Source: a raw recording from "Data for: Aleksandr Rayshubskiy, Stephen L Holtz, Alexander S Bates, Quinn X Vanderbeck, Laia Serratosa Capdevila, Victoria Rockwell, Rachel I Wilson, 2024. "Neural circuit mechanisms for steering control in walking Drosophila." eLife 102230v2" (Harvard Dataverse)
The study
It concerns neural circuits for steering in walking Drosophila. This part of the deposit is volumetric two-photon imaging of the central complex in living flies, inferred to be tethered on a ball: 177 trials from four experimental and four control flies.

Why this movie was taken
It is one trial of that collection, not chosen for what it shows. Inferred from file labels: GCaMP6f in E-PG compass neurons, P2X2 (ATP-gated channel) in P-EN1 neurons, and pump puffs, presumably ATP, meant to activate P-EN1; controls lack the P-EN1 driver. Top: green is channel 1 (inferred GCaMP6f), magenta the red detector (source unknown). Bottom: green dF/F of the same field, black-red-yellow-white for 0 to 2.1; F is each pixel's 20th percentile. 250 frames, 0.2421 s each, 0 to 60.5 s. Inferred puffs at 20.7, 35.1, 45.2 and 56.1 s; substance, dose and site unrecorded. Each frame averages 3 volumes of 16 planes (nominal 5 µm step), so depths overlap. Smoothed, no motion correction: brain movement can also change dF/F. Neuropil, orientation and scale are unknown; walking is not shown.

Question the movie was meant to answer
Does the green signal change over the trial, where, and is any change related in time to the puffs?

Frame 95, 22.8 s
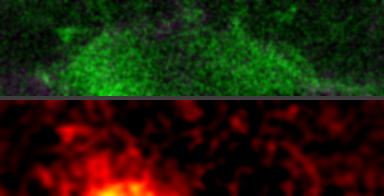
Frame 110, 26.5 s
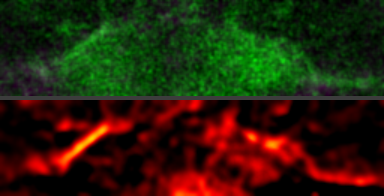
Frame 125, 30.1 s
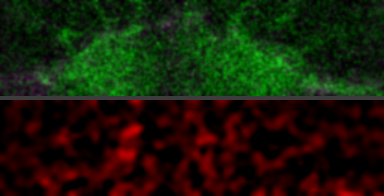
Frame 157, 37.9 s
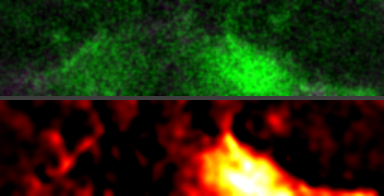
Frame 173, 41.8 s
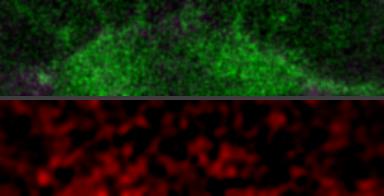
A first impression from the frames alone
The lobe E-PG activity enters after a puff seems to depend on where the bump stood when the puff arrived. Puffs 1 (20.7 s) and 4 (56.1 s) met a bump standing in the extension-bearing lobe. That lobe fell silent and activity then appeared in the opposite lobe, from about 22.4 s and about 57.8 s. Puffs 2 (35.1 s) and 3 (45.2 s) met nearly quiet lobes, and activity went from the midline into the extension-bearing lobe, about 37.2 s and 47.9 s. All four destinations followed prior state, each about 2 to 3 s after the puff. The notes called the route variable and guessed turning. An alternative is that recently active E-PG cells are left inhibited, adapted or short of recurrent drive, so that the reset bump exits to the other side. Four puffs is a tiny sample, the fourth response is weak and not continuous from the midline, and quiet lobes may hide a bump outside the field.

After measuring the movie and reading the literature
Compass bump's exit side not set by prior position
In one recording the fly's compass activity left an artificial reset toward the side it had not occupied (2 of 2 cases), but in a second recording of the same fly it came back first to the side it had left (3 of 3 at the main threshold), and in another fly it went both ways from the same start.

Missing tests first: walking is not in these movies, so the obvious competing predictor, turning, cannot be tested, and only 19 puffs in two experimental flies were counted.

The E-PG compass carries one bump of activity, which ATP puffs onto P-EN1 neurons displace. In fly 23, trial 12, the reader saw puffs meeting a right-lobe bump followed by left-lobe activity (2 of 2), and puffs meeting quiet lobes followed by right-lobe activity (2 of 2), and proposed an after-effect. The events are real. After 20.7 and 56.1 s the right lobe collapsed and the left rose to 0.92 and about 0.3; after 35.1 and 45.2 s the right rose to 1.47 and 1.08. The fourth is weak and baseline-dependent. Four events, perfectly sorted, give p=0.33.

The destination rule did not repeat. In trial 10 of the same fly, three puffs met a right-lobe bump and the right lobe was re-entered first in 3 of 3, although one call is fragile and two returns came at 3.1-3.2 s, just outside the reader's window; the left lobe did not rise above its pre-puff level by 3 s. Pooled, left came first in 2 of 5 standing-right puffs and 0 of 4 quiet ones (p=0.44). In fly 17, with the whole ring visible, 10 of 10 puffs landed at one place, then from the same upper-left prior three bumps went back and three onward, under every setting tried. A driverless control showed no puff-locked rise in 7 puffs (p=0.46).

Measurements against my reading: in fly 23 the right lobe was active at 1.5-3 s in 1 of 5 standing-right puffs but 4 of 4 quiet ones (p=0.048), and base activity lay further left after standing-right puffs (p=0.03). Both are post hoc, uncorrected and in one fly; the drift is p=0.4 in trial 10 alone. Against an after-effect, two quiet puffs followed right-lobe peaks of 2.16 and 1.04 within 4 s and that lobe was regained by about 1.5 s.

Projection over depth, averaging of three volumes and smoothing cannot create lobe-filling activity, but could blur onset order by about one frame. The crop matters more: the ring base is cut off in fly 23, so 'quiet' may mean a hidden bump. Fly 17 does not have that problem.

The source paper, opened, reports that the bump jumps to the same location in a given experiment and returns in 40% of trials through compensatory turns. Both outcomes seen here fit that description. That turning selects between them here is inference. What remains new is only the weak slower-return trend; it is best filed as a small-sample pattern within reported behaviour.

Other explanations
(1) After-effect: recently active E-PG cells inhibited or adapted. For: trial 12, 4 of 4; slower R re-entry after standing R (1 of 5 vs 4 of 4, p=0.048); base activity at 1.75-2.5 s further left after standing R (x 127, 137, 167, 177, 219) than quiet (207, 223, 244, 253; p=0.03), both post hoc; drift is p=0.4 in trial 10 alone. Relative to its own maximum, L equals or exceeds R at 1.5-3.3 s in all three standing-R puffs of trial 10 (0.32/0.01, 0.25/0.20, 0.40/0.15), though mostly a standing L offset. Against: before two 'quiet' puffs R had peaked within 4 s (2.16 and 1.04), yet R re-entered fast, at about 1.5 s; R reached about 2 within 5 s after two standing-R puffs; fly 17 splits 3:3. About 12%.
(2) Return to an internal goal as the only process. For: trial 10 at 7.5 and 42.9 s, fly 17's three returns. Against: trial 12 puffs 1 and 4 and fly 17's three onward exits. A part of the best explanation; alone about 10%.
(3) Hidden bump: 'quiet' means the bump stood below the crop. For: the ring base is cut off in fly 23; L and base weakly active before 35.1 s. About 65%, untestable here, compatible with the best explanation.
(4) Motion, focus or ATP dye bleed: may explain thin rims; not lobe-filling signals. Under 3%.

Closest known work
Nearest opened: PMC12279373, the source paper. Same: preparation, fixed jump site, return in some trials only, return direction tied to turning. Different: non-return trials are not analysed by prior side; nothing established remains new, only the weak slower-return trend. PMC10881397 (opened at passages): 90/180 degree jumps of a virtual environment evoke corrective turns; visual, not P-EN1 puffs. PMC5440168 (seen in search a check, not opened): neurons conjunctive for heading and angular velocity update the compass. Green et al. 2019: not found, not opened; known only as cited by the source. Searches 13, 22, 23, 25, 27 and 30 showed no after-effect of prior E-PG position on exit from a P-EN1-evoked jump; this is limited to open papers.

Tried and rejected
Threshold and baseline sweeps: trial 12 calls robust except the fourth puff with F at the 50th percentile; the trial-10 puff at 53.8 s flips or vanishes in some settings. Per-lobe-maximum scaling favours L over R in trial 10 standing-R puffs but does not survive pre-puff subtraction. Pseudo-puff null: L entries are not chance flicker, which does not test the rule. Base-drift and delay versions: post hoc, one fly. Red channel: no large dye signal; small rises of 0.01-0.06 at 10 of 10 fly-17 puffs, comparable to or below about 2 SD, cause unknown and possibly green bleed-through. Not tested: ball rotation, flies 19 and 22, other trials.

